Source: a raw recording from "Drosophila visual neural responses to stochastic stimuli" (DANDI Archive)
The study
The authors image neurons of the motion-detection circuit in the optic lobe of living fruit flies during visual stimulation. They alter ion channel expression in single cell types to ask how the timing of excitatory and inhibitory inputs to the direction-selective T4 and T5 cells sets speed tuning. Mi1 is an excitatory medulla input to T4.

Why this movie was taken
It belongs to the set of Mi1 recordings, from a female control fly with no manipulation listed (Mi1_GC6f). Mi1 neurons express GCaMP6f, which brightens as calcium rises. One two-photon fluorescence panel (930 nm excitation); 195 frames, 0 to 59.69 s, each averaging 4 raw frames (about 0.31 s), so faster changes are blurred. Times assume 13 Hz; the series header says 3 Hz, taken to be an error. The excerpt is raw frames 3259-4038 of 11576. The session used visual stimuli, but what was shown and when is not stored. Stored frames appear already motion-corrected, which can leave black margins and jumps; 1 px smoothing, fixed contrast, no bleaching correction. Horizontal stripes or uniform flicker are probably stray stimulus light. Scale not recorded; orientation may be rotated or mirrored.

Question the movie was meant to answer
How does calcium in Mi1 neurons of a control fly vary over time during a visual stimulation session, and where in the labelled processes?

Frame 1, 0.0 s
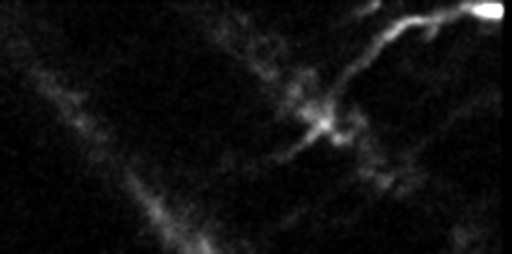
These are Mi1 neurons, columnar cells of the fly's medulla, carrying GCaMP6f so that fluorescence follows calcium. In known anatomy, each Mi1 sends one neurite from a cell body in the outer cortex down through the medulla, with dendritic arbors in layers M1 and M5 and output in M9/10. Lamina neuron L1 releases glutamate, which inhibits Mi1. Brightening in its part of visual space quiets L1, so Mi1 depolarizes, calcium enters, and its terminals in M10 excite T4 dendrites with acetylcholine. L1 is not the whole story: GABA receptors also support Mi1's ON response, which survives loss of the glutamate-gated chloride channel from Mi1 alone (PMC6845231). This control recording asks how that calcium signal varies in time, and in which processes, since Mi1's timing helps set T4 speed tuning.

Here one neurite, in the focal plane over much of its length, runs from a very bright structure at the field's edge, possibly an outer arbor, a thick primary neurite or a cell body, to a knot of varicose branches, then continues as a thinning process. The branches lie within a fainter band formed by neighbouring arbors, and a second, roughly parallel band crosses the tissue farther along. These are probably two medulla layers. No labelled process is seen beyond the second band, so it may be the output level and the first band M5, but that is a guess without orientation or scale.

The branch point outshines the surrounding arbors, but a single frame cannot separate raised calcium from higher expression, thicker processes or better focus, so this serves as the baseline.

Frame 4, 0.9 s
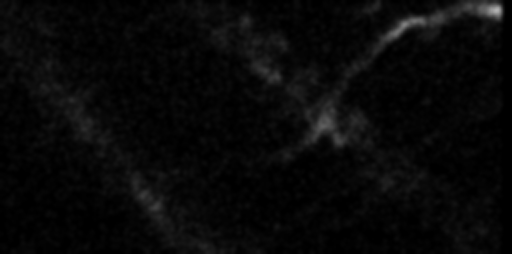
Calcium is probably falling in Mi1 cells across both bands, as when an ON response ends or their part of visual space darkens. Over about 0.9 s GCaMP6f signal drops by some 60% in the varicose branch knot and by about 40 to 75% along the second band. The neurite leading to the knot loses nearly as much, about 55%, so the fall is not confined to the arbors. One patch of the first band, a short way along from the knot, brightens slightly before ending only about a quarter below its start, so neighbouring columns may not be in step.

In known circuitry, darkening raises L1 glutamate release, which opens chloride channels on Mi1, while pumps and exchangers remove calcium. A decline over several tenths of a second also suits GCaMP6f decay. A fall that spreads through neurite and arbors could be calcium lowered throughout the cell, but a small focus shift would look similar, and the stimulus is unknown. The first frame therefore probably caught a raised state rather than a resting baseline.

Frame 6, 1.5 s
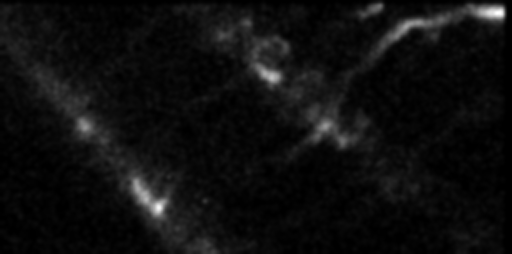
Calcium is probably rising again in Mi1 columns, much more in some than in others, as expected if their parts of visual space brightened and L1 inhibition eased. GCaMP6f signal roughly triples to quadruples over both steps in two patches of the second band, most strongly in an elongated, hooked arbor, and in the first-band patch that had resisted the earlier dimming. The knot gains only about 40%, all of it in the last step and matched by its neurite, so this is not a uniform rise across the population. In known anatomy, neighbouring Mi1 cells view adjacent points in space, so a patterned or moving stimulus would recruit them unequally.

A faint process now extends from the first-band patch toward the second band, as a columnar axon would, but it cannot be traced to a particular bright arbor.

Focus probably shifted too: a ring-like arbor sharpens beside that patch, while the neurite stays faint just before the knot and brightens near the field's edge. The hooked arbor's large gain may therefore combine calcium entry with better focus.

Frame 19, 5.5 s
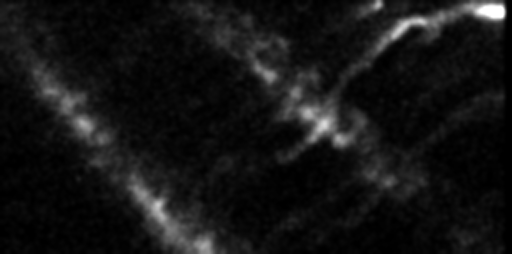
Calcium in the Mi1 arbors probably fell and rose more than once across many columns, as if much of the field of view dimmed and rebrightened. GCaMP6f signal sinks in both bands by 2.5 s, partly recovers by 3.4 s, reaches a low near 3.7 to 4.0 s, then climbs. The ring-like arbor's bright patch is nearly back to its 1.5 s level by 4.6 s and slips again by 5.2 s. In the last step, to 5.5 s, the knot, the second band's outer stretches and the neurite each gain about 70 to 80%, while the ring-like arbor's patch gains about a third. Easing of L1 inhibition over many columns would do this, and the joint rise in both bands fits depolarization reaching both arbor levels of each Mi1.

Columns still differ in how much they rise. The arrangement of arbors hardly changes across the final step, which favours calcium over a new plane, although a general gain shared with the neurite could still include better focus.

A second neurite now runs from the outer side to another first-band patch, and thin processes continue beyond it, supporting repeated columnar cells.

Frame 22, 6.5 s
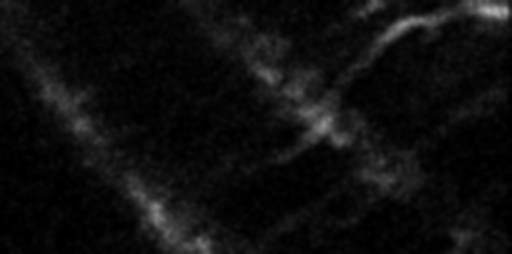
Mi1 calcium probably wavered and then fell across several columns, with movement of the living brain adding some blur. In the second band and the ring-like arbor, GCaMP6f signal dips at 5.8 s, largely recovers at 6.2 s, then drops by about 40% at 6.5 s. The knot, neurite and edge structure instead decline step by step from 5.5 s, without the recovery. Two groups of processes moving differently is hard to explain by one uniform loss of focus, and the arrangement of arbors stays almost unchanged throughout, so a real decline as L1 inhibition returned is plausible. GCaMP6f can lose this much signal in 0.3 s if influx stops.

Arbors do blur slightly in both dips, and the neurite softens a little at 6.5 s, so movement probably deepens them. At 6.2 s the hooked arbor's hot spot in the second band is back at or just above its 5.5 s level while the patch farther along that band stays weaker, another hint that columns differ.

The knot's process can now be followed faintly much of the way toward the second band, supporting one Mi1 axon linking both layers.

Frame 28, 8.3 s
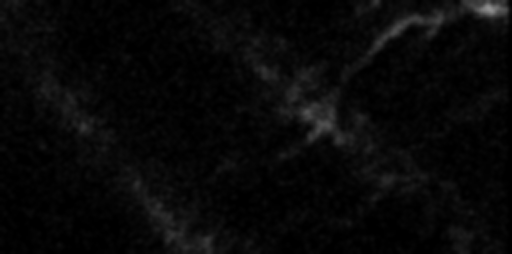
Calcium in the Mi1 arbors is probably falling over nearly two seconds, in many columns and at both arbor levels. GCaMP6f signal steps down from 6.5 to 7.7 s, pauses or rebounds slightly at 8.0 s, then drops to its lowest of this interval at 8.3 s. The hooked arbor loses about two thirds and its hot spot fades almost into its surroundings. The ring-like arbor's patch in the first band loses about 60%, as much as most of the second band. The knot and its neurite each lose about half. The unequal loss therefore separates columns at least as much as arbor levels.

The decline continues while focus improves: at 6.8 s the knot and its process sharpen, yet the second band's outlying patch and the ring-like arbor dim. That supports a real calcium fall. GCaMP6f decays within tenths of a second, so the slower slide suggests calcium influx itself was waning, perhaps through renewed L1 inhibition or adaptation; the stimulus cannot be identified.

A short side branch shows more clearly beside the dimming neurite, so a shifting plane may exaggerate the last drop.

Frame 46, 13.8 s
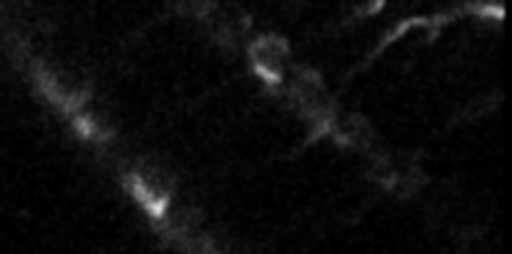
Mi1 calcium probably rose and fell more than once here, at both arbor levels, but the brain also shifted so that different columns were sampled. At 9.2 s GCaMP6f signal brightens in both bands, the knot and its neurite together, then falls by 10.2 s. By 11.1 s the knot and the neurite leading to it have faded to a third or less while the outlying second-band patch and the hooked arbor emerge, and by 12.0 s the ring-like arbor is sharp too, which marks a new plane.

From 12.0 to 13.8 s the layout stays fairly constant, so the comparison is better. The ring-like and hooked arbors peak at 12.0 s, fade by 12.9 s while the edge structure, already faint, barely changes, and stay low to 13.5 s. Then both more than double within about 0.3 s. The hooked arbor ends above its 12.0 s level, but the outlying patch does not. Calcium entry as L1 inhibition eases would explain so quick a rise. The knot and neurite also about double from their low levels, so the event is shared, and residual movement could contribute.

The ring-like and hooked arbors also emerged together at 1.5 s. Part of that apparent recruitment may have been a plane change, but arbors of one cell would also brighten together.

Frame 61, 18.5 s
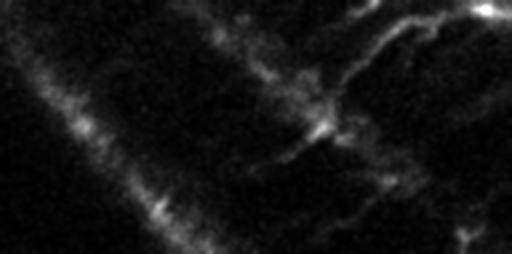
Mi1 calcium probably rose and fell several times across many columns and at both arbor levels, while the brain moved back toward the plane containing the knot. The ring-like and hooked arbors dip at 14.2 s, then brighten in pulses to a peak at 15.1 s. Between 15.4 and 16.0 s the ring-like arbor fades while the knot, its neurite and its process sharpen, so changes across that step cannot be compared fairly.

From 16.0 s the layout is steadier. GCaMP6f signal falls by 16.9 s to about half in the second band and to about two thirds in the knot. The neurite stays sharply outlined but dims by the same third, so calcium may have fallen along the whole process rather than in the arbors alone. Signal returns abruptly at 17.5 s, sags by 18.2 s and climbs again at 18.5 s, as if influx came in short pulses when L1 inhibition eased. The outlying second-band patch gains most in that last step. The edge structure changes with the rest, so movement may share in the swings.

A second process now runs from an outlying first-band patch toward the second band, supporting parallel Mi1 columns.

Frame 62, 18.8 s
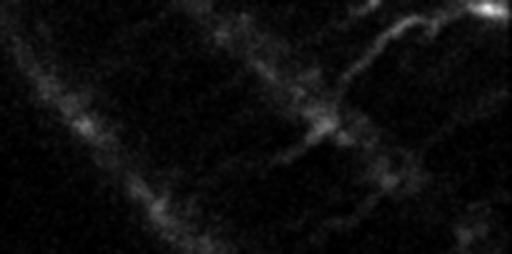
Mi1 calcium probably fell across many columns within about 0.3 s, and the loss reached neurites as well as arbors. The hooked arbor, the outlying patch of the second band, the ring-like arbor's patch and the knot each lose a little under half of their GCaMP6f signal. The neurite loses more than a third and the edge structure about a quarter, so no part of the labelled cells escapes. GCaMP6f can lose this much signal in that time if calcium influx stops abruptly, as when returning L1 inhibition hyperpolarizes Mi1 and pumps clear the arbors.

The arrangement of arbors is almost unchanged, which favours a shared fall in calcium. However, the knot's process grows fainter and a branched process beyond the first band blurs, so a small movement of the focal plane may add to it. The rise at 18.5 s reversed within one frame, so it was a brief ON-like transient at most, or partly momentary refocusing.

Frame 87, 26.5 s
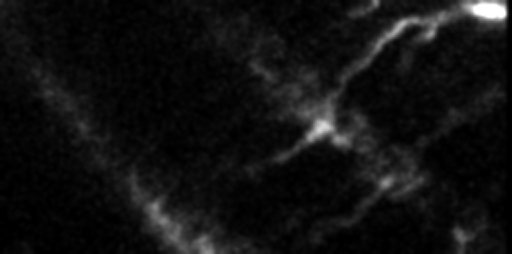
Mi1 columns probably shared short calcium pulses while slow brain movement carried the imaging plane away from the knot's cell and back. After a brief brightening of knot and neurite at 20.0 s, both fade by 21.2 s while the ring-like arbor emerges and the outlying second-band patch stays bright. By 26.5 s the knot, neurite and process are sharp and the ring-like arbor has faded again.

Between 21.2 and 22.8 s GCaMP6f signal in the ring-like and hooked arbors first rises a little, then drops by over a third at 22.5 s. The clearest event follows. From 22.8 to 23.7 s the ring-like arbor's patch, the hooked arbor and the knot all about double at both arbor levels, and by 24.0 s the ring-like and hooked arbors lose nearly half of it. So brief a pulse, with the arrangement of arbors unchanged as it collapses, suits calcium entry as L1 inhibition eased and then returned, though the neurite and edge structure brighten too.

From 25.2 to 26.5 s the knot gains about a third while the outlying patch dims, which could reflect unequal columns or a tilted plane. The neurite, knot and process now join continuously, supporting one columnar Mi1.

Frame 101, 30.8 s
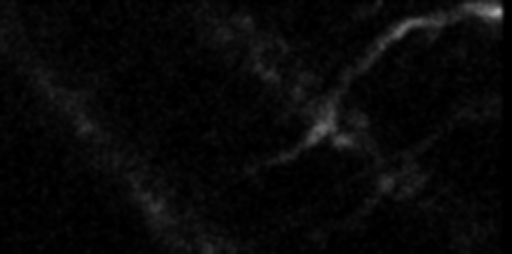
Mi1 calcium probably rose in two short pulses and then waned at both arbor levels, second band first. The knot, its neurite and its process stay traceable throughout, so the sampled cell is largely the same. GCaMP6f signal in the second band sags by 28.0 s, and both bands brighten at 28.6 to 28.9 s, fall back at 29.2 s and rise once more at 29.8 s, as if L1 inhibition eased twice over several columns. By 30.2 s the second band has lost about 40% while the knot and neurite lose less than a fifth. Waning influx, from renewed inhibition or adaptation, would explain this, but a tilting plane could too: the outlying patch near the second neurite's arbor also vanishes.

The fall to 30.8 s has a different pattern. The edge structure, neurite and knot now drop by about half within one frame, while the hooked and ring-like arbors, already low, lose only about a fifth. A calcium fall in the knot's cell would do this, and so would displacement of the brain away from that cell; the neurite also softens near the knot, so movement probably contributes.

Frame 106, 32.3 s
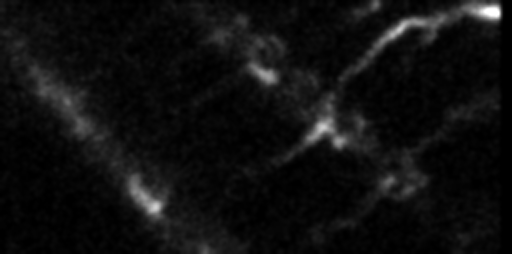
Mi1 calcium probably rose in the neurite and at both arbor levels from 30.8 to 31.1 s, as if L1 inhibition eased over many columns. GCaMP6f signal about doubles in the hooked and ring-like arbors and more than doubles in the outlying second-band patch, while the knot and its neurite each gain 70 to 80%. The edge structure gains only about a sixth, so brightness did not simply recover everywhere. The neurite's equal share means the rise was not confined to arbors, and a tilting plane could contribute.

The columns then part company. The knot and neurite dim at 31.7 s while the hooked and ring-like arbors hold, and these then climb strongly by 32.3 s, joined by the knot. The neurite, its side branch and the edge structure brighten or sharpen too, so brain movement probably adds to any calcium entry. Yet the outlying patch gains little after 31.1 s, so either columns responded unequally or the plane favoured some arbors.

Across these frames the hooked arbor rises in proportion to the ring-like arbor and not to the knot. It is therefore more likely the deeper arbor of the ring-like arbor's cell, although the process between them is not traced here.

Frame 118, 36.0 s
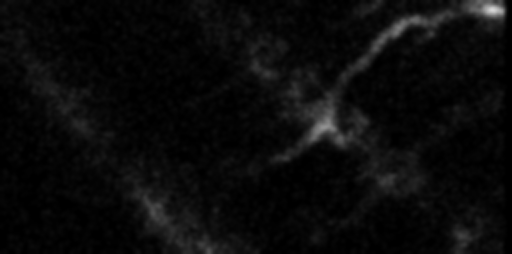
Mi1 calcium probably rose and fell in repeated short pulses across several columns before a deeper fall. GCaMP6f signal drops by 32.9 s in the hooked arbor, the ring-like arbor and the knot, then returns at 33.2 s to about its 32.3 s height in all three and falls again by 33.5 s. Two peaks within a second, with the arrangement of arbors unchanged, fit brief bouts of calcium influx as L1 inhibition eased and returned. The edge structure and neurite join the second peak, so some movement is possible.

After a low near 34.5 s, both bands brighten to about 35.1 s. The hooked arbor about doubles and the ring-like arbor's patch gains some 70%, while the knot and neurite gain only about a quarter to a third. That favours renewed calcium influx reaching both arbor levels, more strongly in the ring-like arbor's column, though the hooked arbor stays below its earlier peaks.

The drop at 36.0 s is harder to read. The second band and ring-like arbor lose about half, while the knot, its process and the neurite lose a quarter or less. That would fit a calcium fall in neighbouring columns, but the edge structure dims and spreads, so the plane probably tilted or shifted too.

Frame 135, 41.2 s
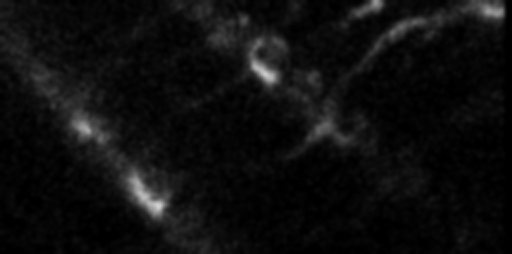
Mi1 columns probably pulsed in calcium while brain movement changed which of them were best sampled. GCaMP6f signal brightens at both arbor levels at 37.2 s, then falls to a low by 37.8 s shared by the neurite and edge structure. From 38.8 to 39.4 s the layout holds and the second band brightens more than the knot, as if L1 inhibition eased over many columns, although the edge structure also gains.

A new plane then emerges: the second neurite's arbor fades by 40.3 s and is almost gone by 41.2 s, as the knot and neurite dim and the outlying second-band patch strengthens. The last 0.3 s looks different. The ring-like arbor's patch gains about 2.7-fold and the hooked arbor nearly doubles, while the knot, neurite and edge structure stay level and the hooked arbor keeps its shape. Such a selective jump suits calcium entering one column as L1 inhibition eased there, though a further slight tilt cannot be excluded.

The hooked arbor and ring-like arbor rise together without the knot, so they probably belong to one Mi1 cell and my suggestion that the hooked arbor was the knot's weakens. The ring-like arbor's faint process heads toward the second band, but its end is not traced here.

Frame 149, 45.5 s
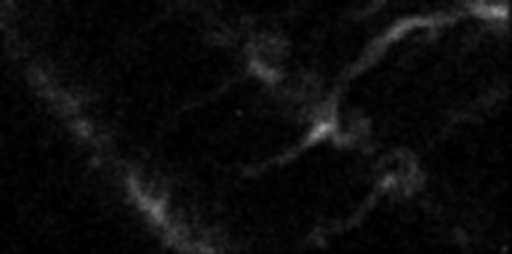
Mi1 calcium probably rose and fell in several pulses across the columns before brain movement brought other arbors into the plane. GCaMP6f signal peaks at 41.5 s in the ring-like and hooked arbors, falls to about half by 42.2 to 42.8 s, and rises sharply at 43.1 s before falling again by 43.7 s. Both arbors keep their shapes throughout, which favours waning and renewed influx as L1 inhibition returned and eased. The neurite and edge structure also dim and recover, so movement or a wider calcium change may share in it.

A smaller rise at 44.3 s is shared by both bands. From then the ring-like arbor fades and the second band dims, while the knot, its process and the second neurite's arbor strengthen. Such opposite changes in neighbouring cells probably owe much to the plane and need not mean opposite calcium responses.

By 45.5 s three roughly parallel processes leave the first band toward the second, the clearest view yet of repeated Mi1 columns. The ring-like arbor's process can be followed most of the way to the near end of the hooked arbor at 43.1 to 43.4 s, and the two arbors pulse in proportion, which strengthens the case that they are two levels of one cell.

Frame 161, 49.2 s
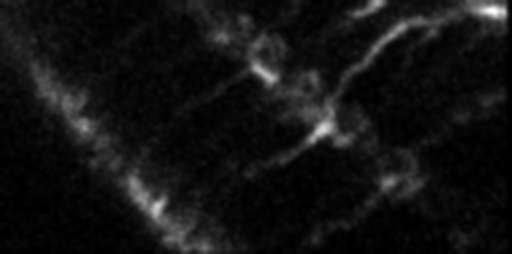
Mi1 calcium probably pulsed rather than waned steadily across several columns and at both arbor levels. GCaMP6f signal jumps at 45.8 s in the knot, second neurite's arbor and second band, falls at 46.5 s, returns at 47.1 s to about the same height, then drops to a low at 48.0 s. The knot, its process and the second neurite stay traceable. The edge structure and neurite change with the arbors, so movement of the brain may share in these swings.

The last rise is more informative. Between 48.6 and 48.9 s little changes; then by 49.2 s the ring-like arbor's patch and the outlying second-band patch about double and the hooked arbor gains some 60%. The edge structure, already bright, and the neurite gain much less. Easing of L1 inhibition would admit calcium this quickly. The second neurite's arbor gains only about a quarter, so columns may have responded unequally, but a sharpening plane probably adds: ring outlines and a neurite segment on the outer side emerge crisply.

Several ring-like arbors now line the first band beside the knot, as expected if each column repeats a similar Mi1 arbor. Their clarity together confirms that the ring-like arbor and knot do not mark exclusive planes.

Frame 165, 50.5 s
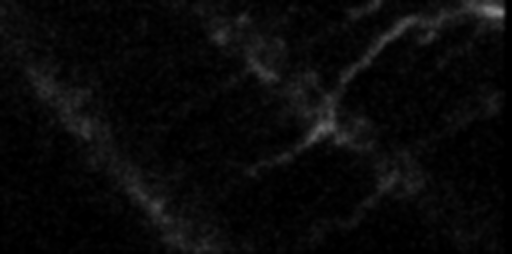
Mi1 calcium probably waned over about a second at both arbor levels, and the last step reached the neurite too. The dip at 49.5 s is poor evidence for a change confined to the arbors, because the neurite and edge structure fade with them and everything largely recovers by 49.8 s.

The frames at 49.2, 49.8 and 50.2 s compare more fairly, since the edge structure stays bright. Across them, GCaMP6f signal steps down by more than a third in the hooked arbor and the ring-like arbor's patch, while the knot holds at first and then loses about a fifth. Influx declining as L1 inhibition returns would explain this, with the ring-like arbor's column leading, though slight blurring may contribute.

By 50.5 s the second band loses more than half of what remained and the ring outlines nearly vanish. The neurite and the knot's process stay crisply outlined but lose 40 to 50% as well, as much as the knot, so the fall is not concentrated in arbors. Calcium may have dropped along the whole cell. The edge structure dims similarly and the neurite's side branch stands out more, so the plane may also have shifted.

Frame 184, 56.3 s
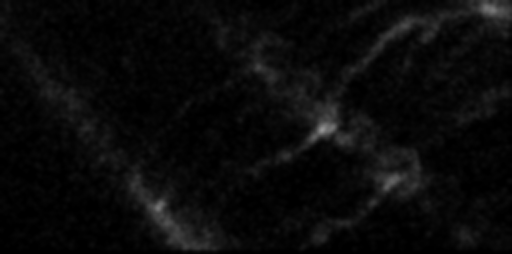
Mi1 calcium probably rose in three short pulses, shared across columns and arbor levels, with the columns weighted differently each time. GCaMP6f signal stays low from 50.8 to 52.0 s. The outlying stretch of the second band brightens first, as a compact spot at 52.3 s, and by 52.9 s the knot, ring-like arbor and hooked arbor have all about doubled. All fall back by 53.5 s, peak together again at 54.2 s, and sink by 54.8 s. The third pulse, to 55.7 s, is strongest in the knot and the nearer second-band stretch, while the outlying stretch hardly takes part and then fades. The neurite shares every pulse.

Repeated easing of L1 inhibition over many columns would give pulses like these. The outlying stretch's head start of about 0.3 to 0.6 s and its absence from the third pulse could mean unequal input to its column, but a tilting brain could produce much of that too. By 56.3 s most arbors dim while the second neurite's arbor strengthens with a crisp outline and sharper process, so refocusing probably drives that last gain.

At 55.7 to 56.0 s the knot's process can be followed faintly, curving to the second band beyond the hooked arbor. The ring-like arbor's process heads for the hooked arbor's near end, as parallel Mi1 axons would.

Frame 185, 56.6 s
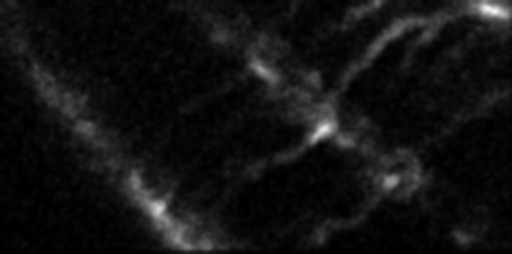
Mi1 calcium probably rose at both arbor levels within about 0.3 s and in all the columns in view, though movement of the brain may have added to the gain. GCaMP6f signal more than doubles along the second band, most strongly at its compact hot spot and in the outlying patch, and nearly triples in the ring-like arbor's patch. The knot gains about three quarters. Eased L1 inhibition over several columns could admit calcium this fast. The neurite about doubles and the edge structure more than doubles, so the rise runs along the whole of the knot's cell or partly reflects better focus; the neurite's side branch and another outer neurite segment also emerge.

The second neurite's arbor shares the gain, but less: it and the process leaving it brighten by about half from an already raised level. Unequal columns or a tilted plane would both do this. Because both stretches of the second band rise together, with the arrangement of arbors almost unchanged, this looks like one shared event rather than successive recruitment.

A short branch extends from the hot spot toward the first band. It moves with the hooked arbor and may be part of it, since no join to the knot's process is seen.

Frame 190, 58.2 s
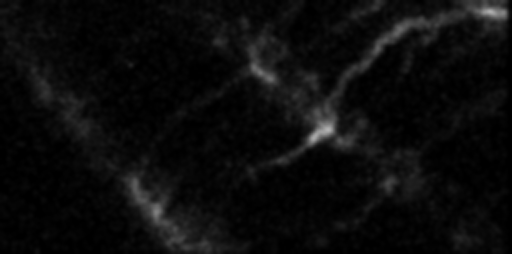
Mi1 calcium probably kept rising to about 57.2 s in the ring-like arbor's column and then fell to half over the next second. GCaMP6f signal in the ring-like arbor's patch and the hooked arbor climbs another 30 to 50% from 56.6 to 57.2 s, then both decline in step by about half to 58.2 s, keeping their shapes. The far stretch of the second band loses nearly half as well. The knot loses only about a tenth and the neurite about a sixth, so neither general blur nor a uniform dimming explains the loss. Returning L1 inhibition would cut influx and let pumps clear the arbors, but the edge structure also dims by half, so a plane shift favouring the knot may contribute. The second neurite's arbor fades earlier, from about 56.9 s, while the ring-like arbor still rises, through unequal columns or tilt.

The ring-like arbor's process can now be followed faintly almost to the near end of the hooked arbor. Together with their matched rise and fall, this makes the hooked arbor very probably the deeper arbor of the ring-like arbor's cell, although the last part of the join is unresolved.

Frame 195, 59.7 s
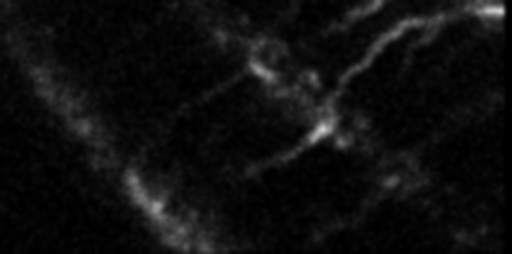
Mi1 calcium probably reached a low at 58.5 s and rose again across several columns and at both arbor levels. GCaMP6f signal recovers slightly by 58.8 s, then climbs most clearly by 59.1 s, by about half in the hooked arbor and the ring-like arbor's patch and a quarter in the knot. It stays raised to 59.7 s, suggesting influx resumed as L1 inhibition eased. The edge structure hardly changes through the low and gains only slightly later, so the arbors' rise is not a general recovery of brightness, although ring outlines sharpen with it and returning focus may contribute.

The second neurite's arbor strengthens with the others, then weakens along with its process by 59.7 s while the second band holds. Unequal columns could do this, but an outer neurite segment is also clearer than at the start, so tilt is as likely.

The hooked arbor again rises and falls in step with the ring-like arbor along its whole length, and the ring-like arbor's process approaches its near end. The hooked arbor is therefore probably one column's deeper arbor, with the knot's own terminal in the neighbouring stretch of the second band.

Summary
Mi1 neurons relay ON signals through the medulla. In known circuitry, brightening relieves L1's glutamatergic inhibition, with GABA receptors also contributing (PMC6845231), so Mi1 depolarizes, calcium enters and its terminals excite T4. Here several columns lie side by side, each with an arbor in the first band and probably one in the second. The ring-like arbor and the hooked arbor are very probably two levels of one Mi1: their signals follow each other closely (correlation 0.95), and the ring-like arbor's process approaches the hooked arbor. The knot's process instead curves to the neighbouring stretch of the second band.

GCaMP6f signal rose and fell repeatedly in all columns, without a steady trend. Many events were pulses of about 0.3 to 1 s, such as those at 23.7, 32.3 and 33.2, 43.1, and 52.9, 54.2 and 55.7 s; others, such as 6.5-8.3 s, declined over one to two seconds. Waning and returning influx, as L1 inhibition changed, would explain them, but no stimulus record confirms this.

Slow brain movement confounded which columns were seen. It favoured the ring-like arbor over the knot near 12 and 41 s and reversed this near 16 and after 44 s.

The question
The movie answers this partly. Mi1 calcium probably fluctuates over tenths of a second to seconds, and most of the frame-to-frame change, about three quarters, is common to arbors at both levels, neurites and neighbouring columns. Two other control flies also show fluctuations shared across the field. The neurite is not spared: its brightness follows the knot's (correlation 0.93) and fell by the same third at 16.0-16.9 s. The arrangement of arbors usually stays the same across the fast steps, which favours calcium over new planes, but a shared change could include brief focus shifts. The best evidence for calcium is where parts differ: at 40.9-41.2 s the ring-like arbor's column jumped two- to nearly threefold while the knot, neurite and edge structure stayed level; at 34.5-35.1 s the hooked arbor doubled against about a third in the neurite; and at 57.2-58.2 s the ring-like arbor's column halved while the knot lost a tenth. Stimulus locking remains unresolved, and without a stimulus record or a second fluorophore the size of the calcium changes cannot be given.

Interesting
1. Mi1 arbors form a row of hollow rings along the first band, clearest at 49.2 s. In the larval medulla Mi1 growth cones occupy a grid-like zone around R8, which encloses R7 (PMC12346307), so adult arbors may likewise surround a column core containing partner axons. The rings are clear; their contents are a guess. Co-labelling L1 and photoreceptor axons would test this.

2. One cell's two arbor levels pulse together, with no lag visible at 0.3 s, as in the ring-like and hooked arbors. Depolarization probably reaches both levels nearly at once, though a plane shift moving both arbors together would look alike. Faster imaging of single labelled cells with a calcium-insensitive red fluorophore would measure any delay and separate calcium from focus.

3. Neighbouring columns sometimes diverge: the ring-like arbor's column jumped alone at 41.2 s, and the outlying second-band patch missed the pulse at 55.7 s. This could mean adjacent columns saw different stimuli or differ in gain. Tilt is a rival, since over several seconds the knot and the outlying patch drift in opposite directions. Mapping receptive fields in motion-tracked volumes would decide.

